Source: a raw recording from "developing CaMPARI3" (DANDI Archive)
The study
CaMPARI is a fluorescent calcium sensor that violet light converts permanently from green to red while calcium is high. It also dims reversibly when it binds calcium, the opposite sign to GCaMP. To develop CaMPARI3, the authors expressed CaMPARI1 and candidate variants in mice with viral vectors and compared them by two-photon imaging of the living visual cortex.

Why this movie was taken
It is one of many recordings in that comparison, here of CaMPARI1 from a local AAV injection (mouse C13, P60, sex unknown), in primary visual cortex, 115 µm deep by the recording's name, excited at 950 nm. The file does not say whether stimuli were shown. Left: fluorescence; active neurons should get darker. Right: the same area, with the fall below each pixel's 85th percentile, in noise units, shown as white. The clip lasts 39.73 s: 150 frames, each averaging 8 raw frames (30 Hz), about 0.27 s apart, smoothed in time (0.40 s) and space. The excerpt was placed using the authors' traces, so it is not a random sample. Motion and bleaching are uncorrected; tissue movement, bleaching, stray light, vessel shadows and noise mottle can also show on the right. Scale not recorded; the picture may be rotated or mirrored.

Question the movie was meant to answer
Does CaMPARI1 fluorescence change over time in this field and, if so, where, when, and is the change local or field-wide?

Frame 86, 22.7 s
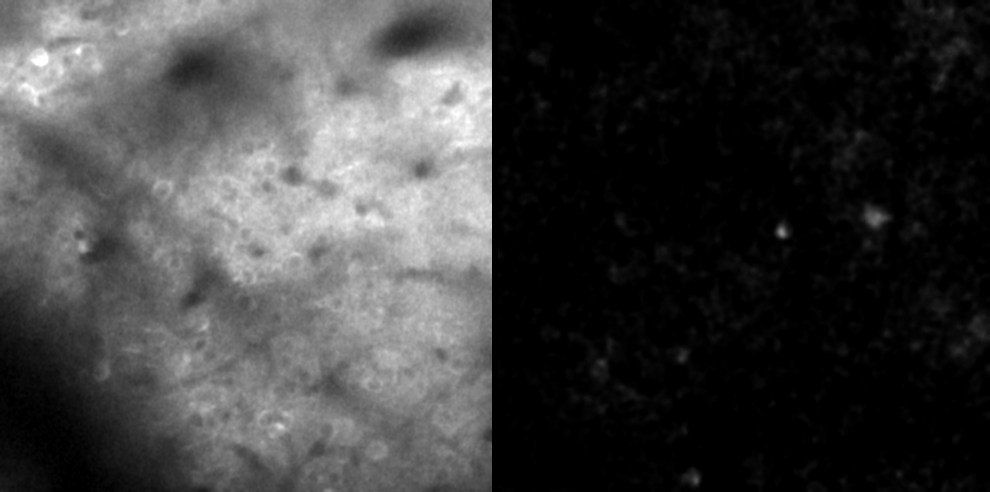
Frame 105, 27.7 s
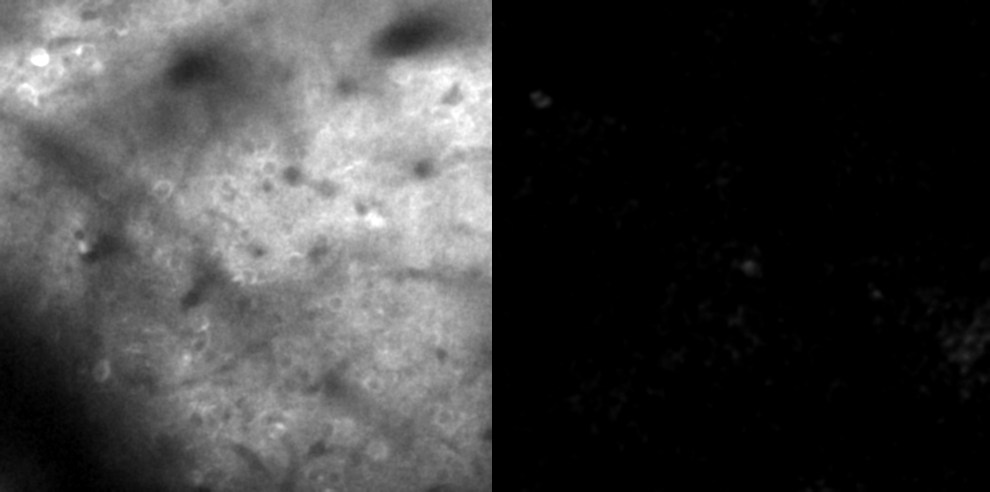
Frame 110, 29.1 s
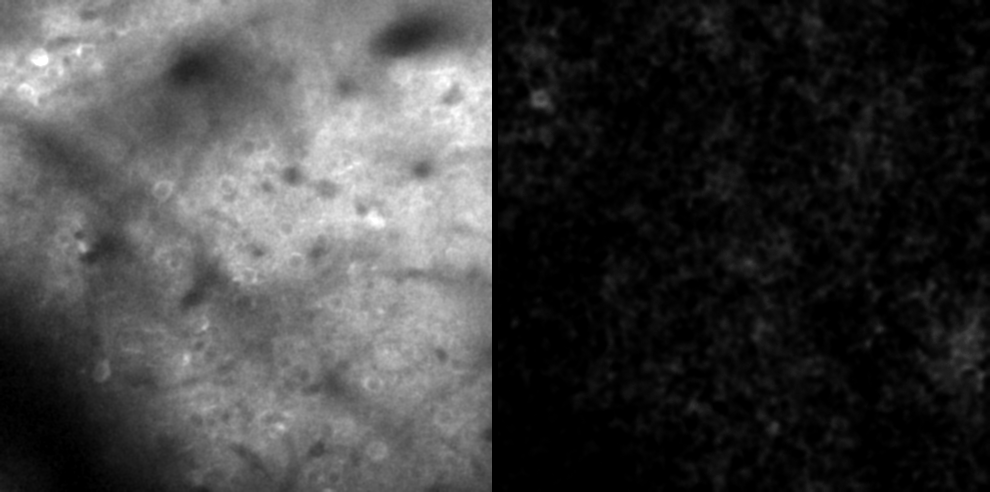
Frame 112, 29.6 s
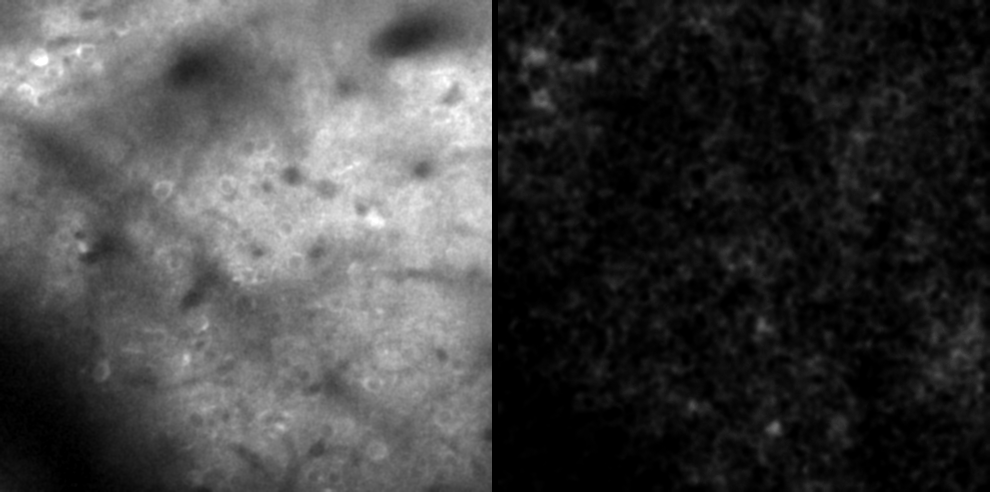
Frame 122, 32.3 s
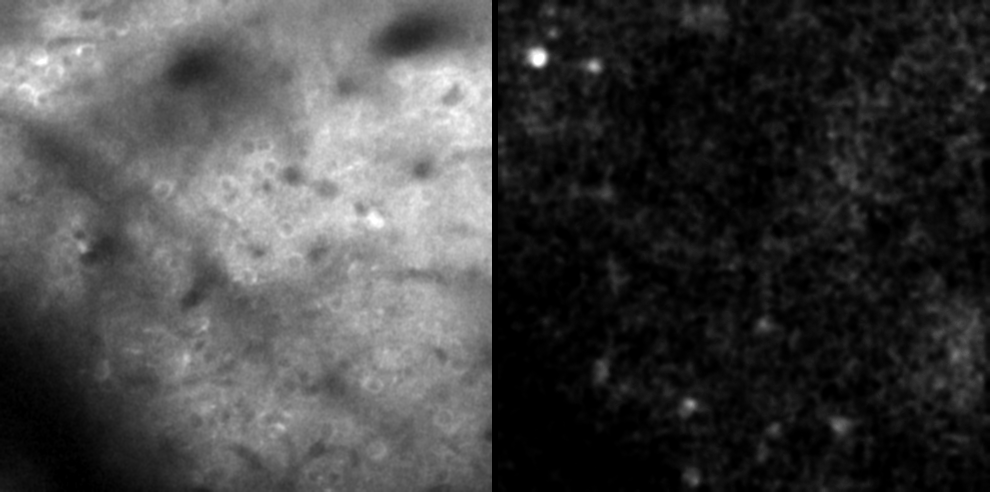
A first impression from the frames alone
Two cells dim mainly outside the shared hazes, as if driven by stimulus offset or the blank period. Seen: the small cell starts to dim at about 21.9 and 33.1 s, which is 5.6 and 5.1 s after the haze onsets near 16.3 and 28.0 s, when the neuropil is recovering. It has no comparable event in the first cycle. A brief weak spot also appears there at about 28.3 s. The flank cell is dim at 0.0 s, faintly near 14.7 s and strongly at 35.7-36.0 s; the two clear events are about 36 s, or three cycles, apart. Established: visual cortex contains offset-responding and stimulus-suppressed neurons. Inference: if the 12 s rhythm is a 4 s stimulus plus blank, these cells could be responding to offset or released from suppression. Two events per cell cannot exclude chance spontaneous firing.

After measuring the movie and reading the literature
A cell that dims after the stimulus, perhaps
In mouse visual cortex, one small cell really does dim twice shortly after the likely end of a repeating stimulus, but two events are too few, and similar cells in other recordings are not clearly more common than chance, so it may be an ordinary stimulus-offset cell or just spontaneous firing.

First, what went against the offset reading. There is no stimulus log, and the full recording, which would hold about 26 offsets, was not available. Across five usable recordings, 6 of 114 active sites dimmed after the inferred offset in at least two cycles; shuffling gray-period events gives 3.5 (p 0.11). An earlier rotation null showed no excess. The same method finds 24 stimulus-onset cells, but none in the recording that supplies most post-offset cells. The class is therefore not established.

What is seen is sound. The small ring-shaped cell dims by 13% and 18%, with half-falls at 21.87 and 33.07 s, far beyond random neuropil discs. That is 2 of 3 cycles; cycle one has only a marginal 4.5% dip. The second event starts at a second neuropil minimum, not in clear recovery.

The timing has a real clock behind it. Neuropil dims most steeply at 4.8, 16.8 and 28.8 s, the same recording phase each time. Six recordings jointly give 12.04 s, matched by 0 of 1,000 random alignments. Each movie's phase is predicted by the others to within 0.5 s in five of six, and 1.1 s in the sixth. One short movie alone prefers 8 s. The related CaMPARI1/2 study used 4 s gratings followed by 4 or 8 s of gray, so I infer a grating at phase 8-12 s. The small cell then falls 1.9 and 1.1 s after offset, where the population onset response itself lags 0.9 s.

I had considered suppression during the grating, because the cell brightens 3.8% within two of three hazes while 12 of 12 comparison sites do not. Measured against the level just before the haze, the change is only -0.5 to +0.7%. The cell escapes the haze or recovers during it; suppression is not shown.

The flank cell is real but a poor second example. Its first onset lies outside the clip, a weak dip falls mid-gray, and its strong event coincides with a small field-wide dip.

Three cells in two other movies dim in three of three cycles, which keeps the offset idea alive at about 45% for the small cell; chance firing is about 40%.

Processing matters: the clip was placed on a strong local dip, favouring large isolated events, and 0.40 s smoothing with 8-frame averaging blurs onsets. Neither would create a ring-shaped dip in the left panel, but excerpting limits us to three offsets. Axial motion is untested.

Offset and late V1 responses are known. Compared with PMC9871923, which scores only the grating window, what remains new is at most a few candidate cells.

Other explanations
1. Chance spontaneous firing: 40% small cell. For: two events, picked afterwards; two random events fall within 0.8 s of the same phase about 13% of the time (inference); p 0.11 across sites. Against: three cells elsewhere in three of three cycles.
2. Spontaneous or network-wide event, flank cell: 75%. For: onset phases unseen, 6.7 (weak) and 3.3 s; coincides with a field-wide dip.
3. Late network reactivation instead of a true OFF response: within the 45%, not separable. For: other movies' events mostly 1.4-3 s after offset; several cells of rec_15977339 fall together near 170.5 and 194.7 s. Against: the second small-cell event is earlier.
4. Suppressed-by-contrast cell (e.g. VIP): 5%. For: cell does not follow the haze. Against: no rise above pre-haze level, transient dims; cell type unknown.
5. Delayed direction-tuned ON response: 8%. Against: starts after the inferred 4 s grating.
6. Artefact: about 2%. In-plane motion, saturation, ratio and neighbour leakage checked; axial motion not tested.

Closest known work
Nearest: PMC9871923 (opened, passages): CaMPARI1 in mouse V1, 950 nm, 30 Hz, light anaesthesia, dimming during gratings. Differs: the passages read report no post-offset dimming. Left as new: possible single-cell examples of post-offset dimming in CaMPARI1, not a new kind of response.
PMC4537103 (opened, passages): mouse V1 late reactivation hundreds of ms after a brief grating flash, lasting about 2 s; mentions the well-known OFF response. Differs: awake, under-50 ms flashes, no evident late LFP above 200 ms.
PMC7591255 (opened, passages): high-contrast gratings suppress many VIP cells. Differs: suppression, which is not shown here; no rebound in the passages read.
PMC12369306 (opened, passages): rebound after optogenetic stimulation in anaesthetised mouse V1, sub-second.
PMC5519560 (opened, passages): neuropil responds to gratings strongly and reliably, like the haze.
PMC6971207 and PMC6202339 (opened, passages): nothing on post-offset firing.

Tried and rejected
- 8 s cycle: joint score 0.42 vs 3.10 at 12 s; only rec_15977356 alone preferred 8 s.
- Spontaneous 12 s rhythm: rejected by common phase across recordings.
- Motion, saturation: rejected.
- Suppression then rebound: withdrawn, because late haze is not above the pre-haze level.
- Population OFF excess: not supported. Rotation null p 0.59 (contaminated by ON-locked cells); gray-shuffle null p 0.11; repeat sites 6 at 0.5-3.5 s, 7 at 1-4 s (main cell lost), 2-3 in later gray windows, 24 in the 8-11 s ON window as positive control.
- In rec_15977332 no site repeated in the ON window, so the method's control fails in the movie giving most post-offset cells.
- Flank cell as a three-cycle repeat: untestable, first onset outside clip.

